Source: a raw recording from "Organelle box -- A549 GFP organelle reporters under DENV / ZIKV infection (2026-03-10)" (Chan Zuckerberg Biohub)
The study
Live A549 human lung adenocarcinoma cells, each well carrying one GFP-tagged organelle marker (NPM1, H2BC21, ACTB, SLC3A2 or G3BP1), were imaged in 3D every 6 h on a spinning-disk confocal in two uninfected wells, a dengue virus well and a Zika virus well.

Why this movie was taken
It is one of 8 fields of the dengue well (C1) with the NPM1 marker, part of a systematic collection; it was not chosen for what it shows. Left panel: GFP-tagged NPM1, a nucleolus marker, as a maximum projection that may not span the whole cell depth, shown at gamma 0.7 with fixed contrast; the brightest parts can saturate. Right panel: label-free phase of the same field, one plane, reconstructed from brightfield. Scale 0.353 µm per pixel (fluorescence is reduced in size). There are only 4 frames, at 0, 6, 12 and 18 h after the first; filming began a few hours after virus was added, dose not given. No channel reports which cells are infected. Cells can move, divide or detach unseen between frames. Bleaching, drift and focus are uncorrected. Fields of one well may overlap and are not independent replicates.

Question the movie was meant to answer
Do the distribution and brightness of NPM1, and the shape and number of the cells, change over 18 h in the dengue-exposed well, and does any change differ from uninfected and Zika wells?

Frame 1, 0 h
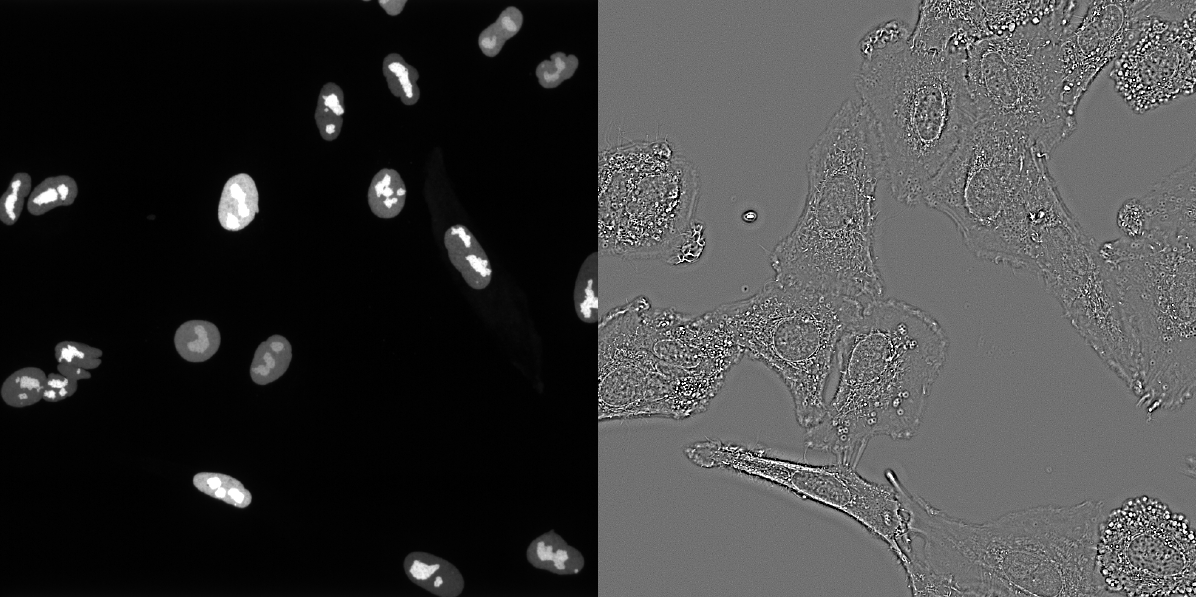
These A549 lung carcinoma cells are in interphase and appear to be organising working nucleoli, where rRNA is transcribed, processed and assembled into ribosomal subunits. NPM1 is an abundant chaperone of the nucleolar outer layer, the granular component. In other work it condenses there with rRNA and ribosomal proteins while exchanging with a nucleoplasmic pool, and it disperses when rRNA synthesis is blocked.

Dengue virus copies its RNA on ER membranes in the cytoplasm, but its capsid and NS5 proteins can enter nuclei, and capsid can reach nucleoli. The experiment therefore asks whether exposure redistributes NPM1 or alters the cells.

At this baseline, NPM1 fills one to several irregular, lobed nucleoli per nucleus, with a weaker nucleoplasmic pool, a pattern typical of growing cancer cells. Cells differ severalfold in signal. Some have dim nucleoli with little contrast against nucleoplasm, while another has a very bright nucleoplasm; unequal tagged-protein expression is probably responsible, though stress is possible. One elongated cell also carries faint cytoplasmic signal, and one nucleus beside its neighbours is deeply lobed.

Most cells are spread and attached, with open space between groups, but a few are compact and packed with granules or vesicles. That could reflect stress or ordinary heterogeneity, and infection cannot be assigned to any cell.

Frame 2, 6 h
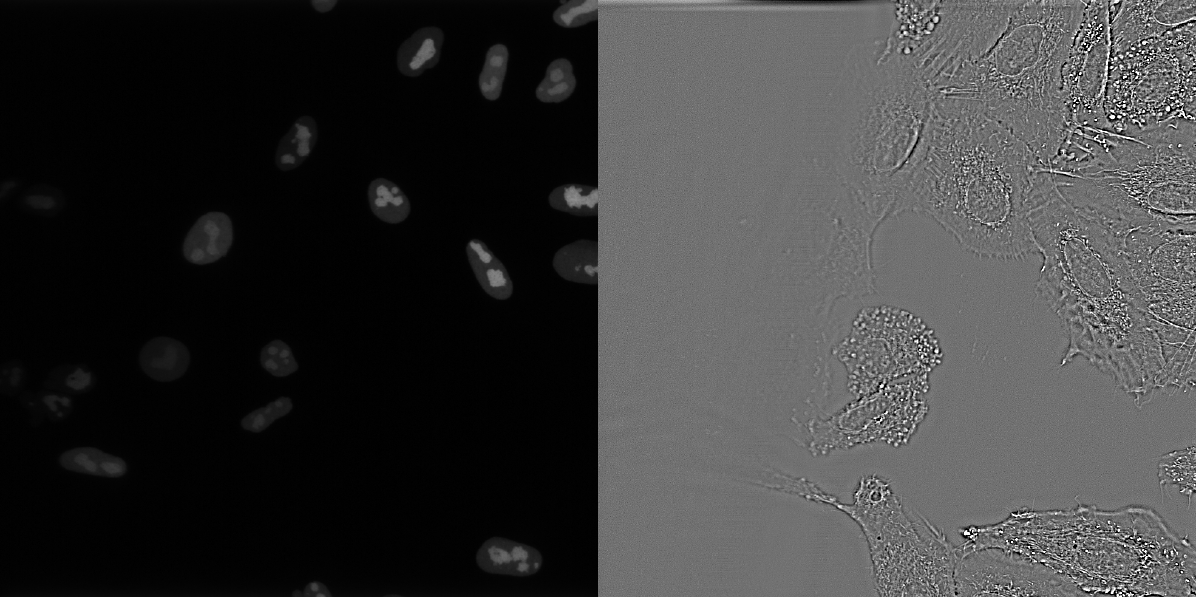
The cells keep organised nucleoli through these 6 h, with no sign of the NPM1 dispersal expected when rRNA synthesis is blocked. Wherever nuclei can be read, NPM1 still fills compact, lobed nucleoli above a weaker nucleoplasmic pool. Every nucleus is dimmer, by about threefold in the group beside the open space and tenfold or more where phase detail also vanishes. Many of these dimmed nuclei keep fairly crisp edges, so a loss of light on its way to the camera explains the graded fall better than defocus or falling NPM1; a second field of this well dims too, while the uninfected and Zika fields checked do not. Cells missing from phase there have not necessarily detached, because several of their nuclei remain faintly visible.

One cell probably divided unseen: two smaller nuclei, each about 70% of the earlier area, in touching, compact, granular cells, now occupy the place of one dim oval nucleus. One holds several small, separate nucleoli. In other work, daughters rebuild nucleoli at several rDNA sites and these later fuse, which would fit. Arrival of a neighbour is the alternative.

Elsewhere cells have shifted position, as motile A549 cells do. Nothing here points specifically to dengue.

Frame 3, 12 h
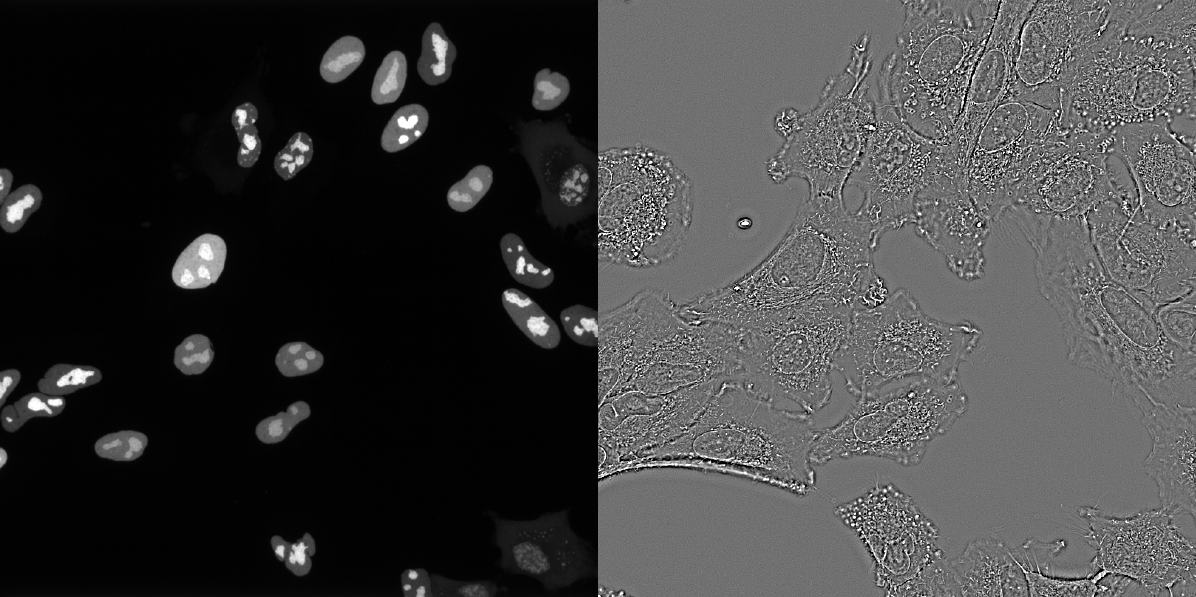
The cells still keep most NPM1 in compact, lobed nucleoli, so rRNA synthesis has probably not shut down across the field. Nearly all nuclei brighten together and spread cells reappear where phase had faded; this supports an optical loss at 6 h and argues against a true rise in NPM1 now.

The granular pair has flattened and spread, both nuclei are about 30% larger, and the one with several small nucleoli now has fewer, rounder ones. Growth and nucleolar fusion in G1 would fit the suspected division, though recovery from stress could look similar.

Three cells break the pattern, with NPM1 throughout their cytoplasm. Two lie side by side, one cut by the field edge, with equally dim, finely speckled nuclei that lack large nucleoli; the whole one has small cytoplasmic NPM1 foci. They are probably sisters just out of mitosis. In other cells, NPM1 lingers into G1 in cytoplasmic nucleolus-derived foci while prenucleolar bodies assemble in the nucleus [PMC3347620]. The third, farther away, has similar cytoplasmic foci but several bright nucleoli among specks, as if further along. Nucleolar stress or a leaky nuclear envelope is less likely, though not excluded.

A nucleus pinched into two lobes, or two touching nuclei, and its neighbour also carry small extra foci, perhaps after another division. A compact granular cell has a nucleus split into three lobes. None of this identifies infection.

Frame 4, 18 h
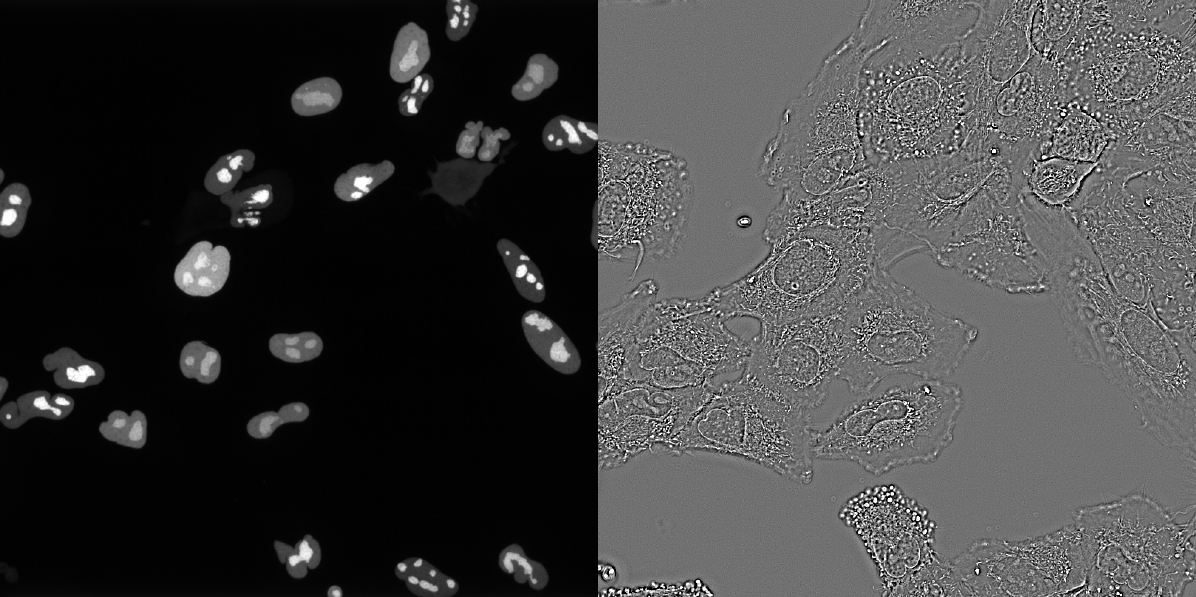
Most cells keep NPM1 in compact nucleoli at similar brightness, so there is no sign of field-wide nucleolar disruption. The strong cytoplasmic NPM1 of 12 h is gone from both places: nuclei nearby now hold discrete nucleoli. If these are the same cells, nucleoli re-formed, as daughters do in G1, though movement leaves identity uncertain. A cell near the earlier pinched nucleus still has faint cytoplasmic NPM1 and an irregular, deeply lobed nucleus with fragmented nucleoli.

One cell probably divided unseen: two lobed, almost mirror-image nuclei with low-contrast nucleoli, each a little under half the area of a similarly dim nucleus seen nearby before, now lie together. A compact cell touching them has NPM1 spread almost evenly, slightly weaker in its mottled centre, and no distinct nucleus. It is probably in mitosis, when NPM1 disperses. Its angular, spiky outline does not argue for death, because an uninfected metaphase cell in this experiment has the same outline, but no chromosome plate is resolved here.

Several nuclei, including the brightest, are newly indented. Dengue-remodelled ER might press on nuclei, but crowding, migration or abnormal division could too. Lobed nuclei were present from the start and also occur in uninfected fields, so lobing alone does not mark infection.

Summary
NPM1 concentrates in the nucleolus, where cells build ribosomal subunits, and a weaker pool occupies the nucleoplasm. Dengue virus replicates in the cytoplasm, although its capsid can reach nucleoli [PMC11926096]. At 0 h most cells held lobed, NPM1-rich nucleoli, with severalfold differences in signal. At 6 h those nucleoli persisted; the dimming was graded across the field, came with lost phase detail and largely reversed by 12 h, so it was probably optical. A probable division left a compact pair of cells by 6 h, which had spread by 12 h as their nuclei enlarged and one's several small nucleoli became fewer and rounder. At 12 h three cells had NPM1 throughout their cytoplasm; two were probably sisters just out of mitosis, with speckled nuclei and, in the whole one, cytoplasmic foci. By 18 h nearby nuclei held discrete nucleoli, though identity is uncertain. Nuclei rose from roughly 19 to 27, counting those cut by the field edge, through probable division and migration. By 18 h several nuclei were indented, and one compact, angular cell held diffuse NPM1, probably in mitosis.

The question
The movie answers this partly. Comparing 0, 12 and 18 h, most cells keep nucleolar NPM1, with no lasting field-wide loss of brightness; 6 h cannot be used for brightness. A minority have NPM1 in the cytoplasm, clearest at 12 h, in a pattern that fits mitotic exit. Cells do not round up or disappear en masse, and more nuclei occupy the field at the end. More nuclei are indented at 18 h than at 0 h, in this one field. Uninfected fields also contain mitotic cells with diffuse NPM1, cells with cytoplasmic NPM1, paired and deeply lobed nuclei, and rising nuclear numbers, so none of these is specific to dengue. The few fields compared cannot show whether any of them is more frequent in the dengue or Zika well, and without an infection marker or a pre-virus frame no change can be assigned to virus.

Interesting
First, several nuclei that remain near their earlier positions become notched or lobed by 18 h, including the brightest, which was oval at 0 h. Pressure from remodelled ER, cytoskeletal force or a weak lamina could do this. The shape change is fairly certain, its cause unknown, and lobed nuclei occur without virus. Score nuclear outlines blind in all wells, then stain lamin and viral NS3 or dsRNA.

Second, one cell with a pinched or double nucleus has faint cytoplasmic NPM1 at 12 h, and a probable match nearby at 18 h has it too, with nucleoli in separate pieces. Unlike the strongly cytoplasmic cells of 12 h, it has not clearly resolved. This could be abnormal division, nuclear leakage or nucleolar stress; confidence is low. Film every 10 minutes with DNA and nuclear-import reporters.

Third, two lobed, near mirror-image nuclei at 18 h have low-contrast nucleoli, which could be early G1 sisters or cells with reduced rRNA synthesis. Each is a little under half the area of the dim nucleus seen nearby at 12 h, whose nucleoli already had low contrast, and similar pairs occur in uninfected fields. Confidence is moderate to high for sisters, low for reduced synthesis. Track them with H2B and label new RNA with 5-ethynyl uridine.

